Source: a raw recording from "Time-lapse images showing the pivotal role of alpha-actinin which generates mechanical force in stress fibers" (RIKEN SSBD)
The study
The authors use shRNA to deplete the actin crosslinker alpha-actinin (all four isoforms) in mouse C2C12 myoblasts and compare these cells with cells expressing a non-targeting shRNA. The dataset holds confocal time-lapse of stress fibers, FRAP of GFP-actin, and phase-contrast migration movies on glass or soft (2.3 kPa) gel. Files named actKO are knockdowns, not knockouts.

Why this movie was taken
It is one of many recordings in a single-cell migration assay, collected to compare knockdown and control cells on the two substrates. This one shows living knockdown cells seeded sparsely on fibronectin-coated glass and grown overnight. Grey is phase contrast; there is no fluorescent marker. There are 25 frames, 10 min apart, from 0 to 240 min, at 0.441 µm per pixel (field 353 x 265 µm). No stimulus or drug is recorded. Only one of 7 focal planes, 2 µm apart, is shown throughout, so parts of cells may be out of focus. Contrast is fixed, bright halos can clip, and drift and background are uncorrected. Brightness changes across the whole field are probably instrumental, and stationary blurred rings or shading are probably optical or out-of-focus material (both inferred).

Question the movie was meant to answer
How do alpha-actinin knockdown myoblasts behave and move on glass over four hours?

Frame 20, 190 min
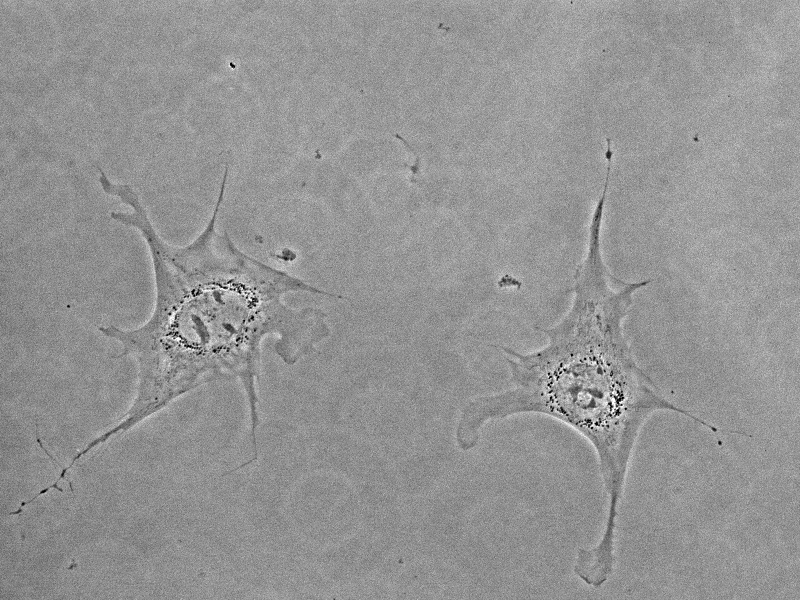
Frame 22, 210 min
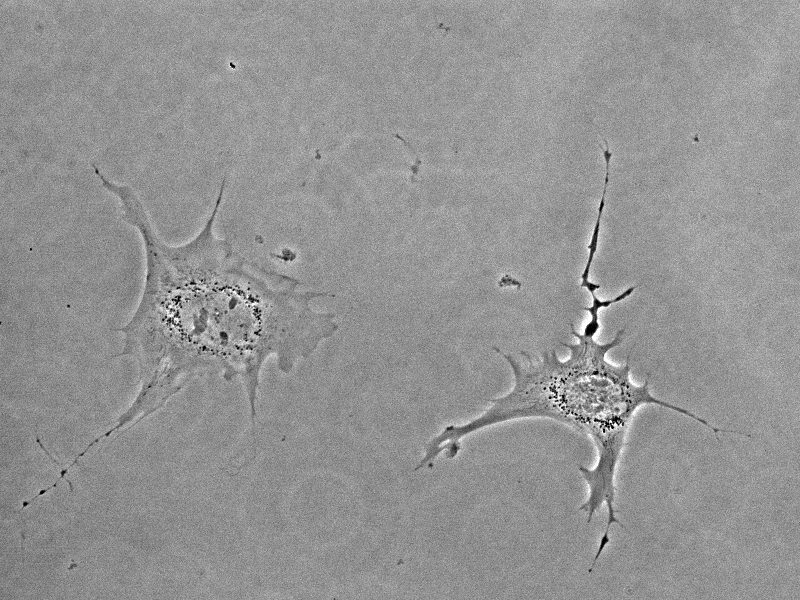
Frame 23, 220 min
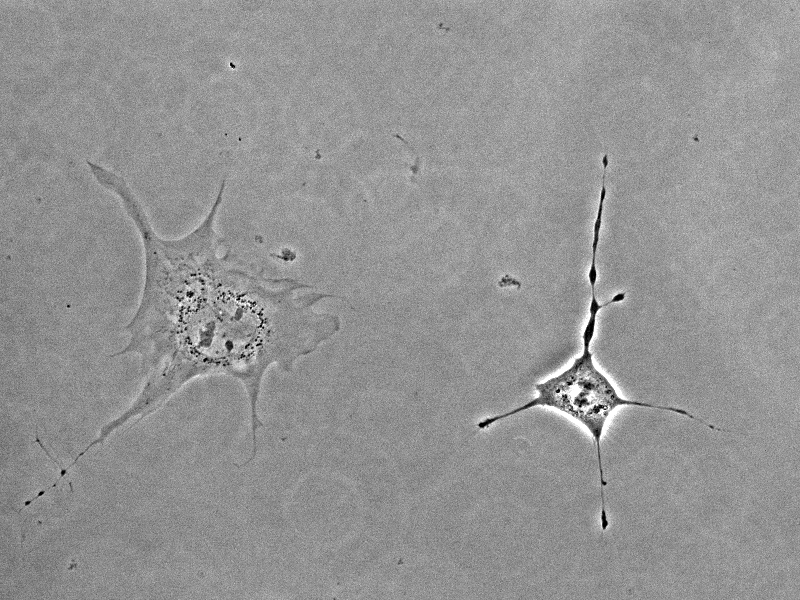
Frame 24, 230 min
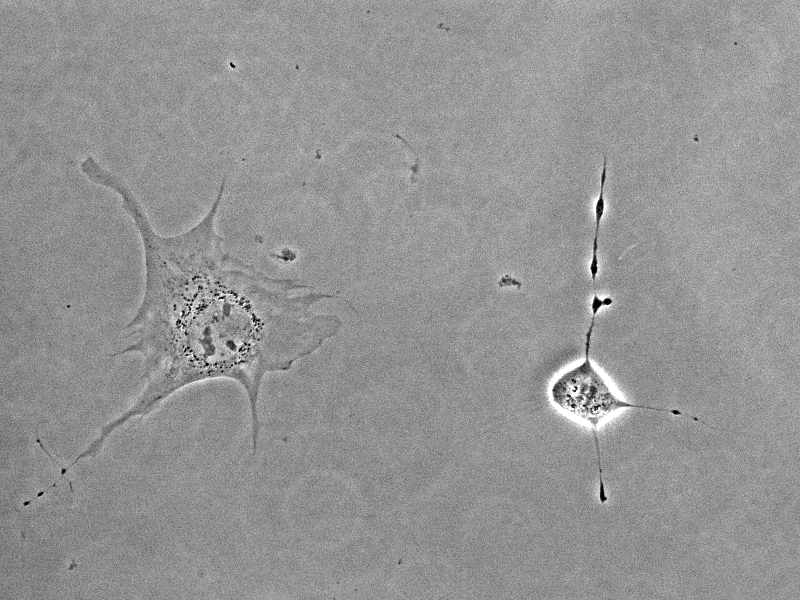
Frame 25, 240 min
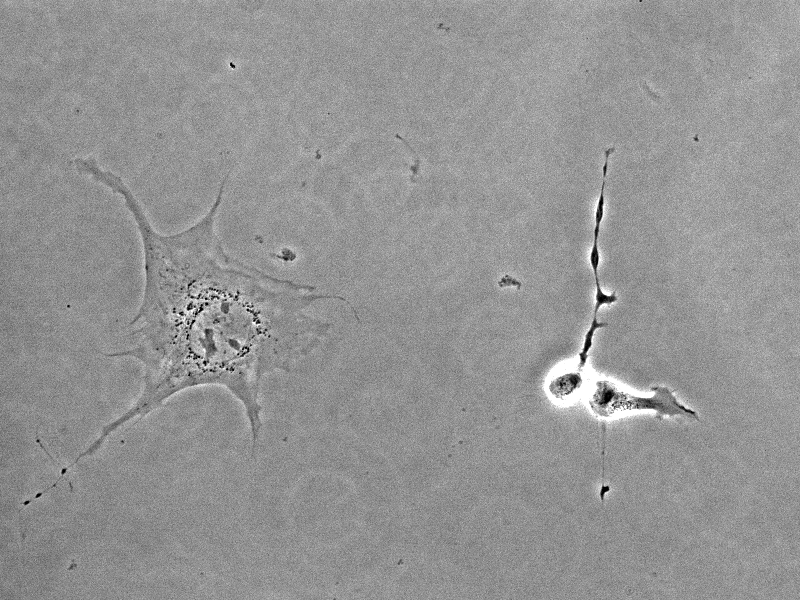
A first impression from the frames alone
Older, already thinned anchors survive rounding while newer broad feet slip or let go. Seen: the upper and right arms were present at 0 min and were threads by 190 min; both hold their far ends through rounding. The lower foot, built from about 40-50 min and broad at 190 min, slips inward by tens of µm. The left arm, rebuilt from about 150-170 min and also broad, slips and is gone by 230 min with no visible residue. Anchor survival therefore ranks with age and with having been reduced to a thread before mitosis. Inference: mature adhesions, or adhesions already selected by earlier peeling, may resist mitotic disassembly. If so, a cell's migration history would set which anchors its daughters inherit. Age and thinness are confounded in this one cell.

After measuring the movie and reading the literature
Four arms of one dividing cell retract differently
As one muscle precursor cell rounded up to divide, one long arm held, two slipped and one let go; how old an arm was fitted only two of the four, while the arms already thin just before rounding slipped least, which one cell cannot turn into a rule.

The tests that this idea needs cannot be run here: no second mitosis was found in the frames viewed of five other movies, there is no adhesion label, and no dividing control. Everything below is one knockdown cell with four arms.

A dividing myoblast must let go of most of the glass. This one rounds at 210-230 min and divides by 240. A static mark moves by no more than a pixel and the focal plane is constant, so the large slips are biological. Along each arm, the upper end holds within about 2-3 um up to 230 min and reads slightly further out at 240. The lower end slides in by about 38 um, then stops, still tethered. The left arm disappears between 220 and 230 min. The right arm's faint tip recedes about 10 um by 230 min, and by 240 the only end there is a daughter's protrusion. So the right anchor does not simply hold, as first reported.

Does age explain this? It fits two arms of four. The left arm was present at 0 min and was a dark-tipped thread at 100-160 min before broadening again, yet it alone left no visible residue. The right arm is old and slips. The upper arm is old, but its holding point was first covered only at about 90-100 min, and it was a broad foot until about 160 min. Arm age and contact age are different things, and contact age also fits only two of four.

One measurement favours the first reader. The two arms that were threads at 190 min slipped least and the two broad ones most: four of four in order, though such a split arises one time in six by chance. It need not mean stronger anchors. A thread has already retracted, while a broad foot still has its area to withdraw. A contracting, non-dividing cell elsewhere gives no clear ordering.

The likely account is ordinary, and its mechanism is inferred from papers. At mitotic entry adhesions shrink to small sites that anchor retraction fibres; fibres can sever when contractility rises. In C2C12 cells, alphaVbeta5 sites outside the rounded body anchor these fibres and are reused by daughters, the nearest result that I opened. That daughters follow the mother's footprint is established. What remains is an untested lead: an arm's state just before rounding, rather than its age, may set how far it slips. The source paper was not found, so its silence is judged from the record and from a review.

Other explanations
1. Arm age protects (about 5%). For: upper holds and old; lower is new from about 40 min and slips. Against: 2 of 4 fit; left is old and lost, right is old and slips. The left arm can be rescued only by calling it rebuilt at 150-170 min.
2. Adhesions selected by earlier peeling resist mitotic disassembly (about 10%). For: thread state at 190 min orders slip in 4 of 4. Against: the left arm was a thread at 100-160 min and was lost after re-broadening; the right thread slips. The needed test (labelled adhesions, many cells) cannot be run here.
3. Contact age: newest glass is given up and a slipping arm catches on glass covered about 110 min earlier (about 8%). For: 2 of 4, the upper holding site and lower stopping site were both first covered at 90-100 min. Against: 2 of 4, left leaves glass covered for over 200 min and the right tip slips from glass covered early in the movie. Inner glass is nearly always older in an advancing arm; coverage is not adhesion.
4. Arm length, direction or body displacement (about 5%). Not separable in one cell.
5. Artefact (about 2%). Slips of 10-38 um far exceed the static mark's 1 px, in one constant focal plane. Fading can exaggerate the right slip only.
6. Knockdown effect: cannot be tested; no mitosis seen in either control.

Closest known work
Nearest: PMC10920918 (opened). In the same cell line, C2C12, alphaVbeta5 adhesions outside the rounded body anchor mitotic retraction fibres and become focal adhesions again as daughters respread. Same: selected sites hold the mitotic cell and are reused. Differs: labelled; the passages read do not relate age or thinness of an arm to slip. Left as new: only an untested one-cell description of unequal slip.
PMC9106588 (opened): kindlin loss at mitotic entry shrinks adhesions, leaving small sites in retraction fibres; no age rule in the passages read.
PMC7614879 (opened): retraction fibres carry a memory of the mother's footprint, and RasV12-driven contractility severs them; oncogene, MCF10A cells.
PMC10104879 (opened): proposes that retraction-fibre anchors are remodelled focal adhesions; concerns integrins bound during mitosis, not age before it.
PMC4910015 (opened): edge retraction during rounding tracks the division axis; no anchor age.
PMC7619237 (search abstract only): isomorphic mitosis preserving interphase shape; here the body rounds.

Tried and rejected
Drift by phase correlation failed on a software argument; template matching replaced it. The box tip tracker was contaminated by specks (for example lower arm 575 px at 240 min) and was replaced by kymographs. Segmentation missed faint tails and was not used.
Correction to my earlier draft: I had said that in ACTKDonGlass_0203_10 the broad end slips less than the thin arms. That used x only; total movement is 42 px for the broad end against 34 and 51 px, so it gives no ordering and I withdraw it as evidence.
Could processing have made the result? Kymographs take the darkest value across a 20-44 px wide strip, so specks or curved arms can shift single readings (left at 240, upper at 190 min). Only one of 7 focal planes is shown, so a thin tail can fade without detaching, and 10-min sampling hides brief re-attachment. None of these would create the lower arm's 38 um slip or the upper arm's hold.

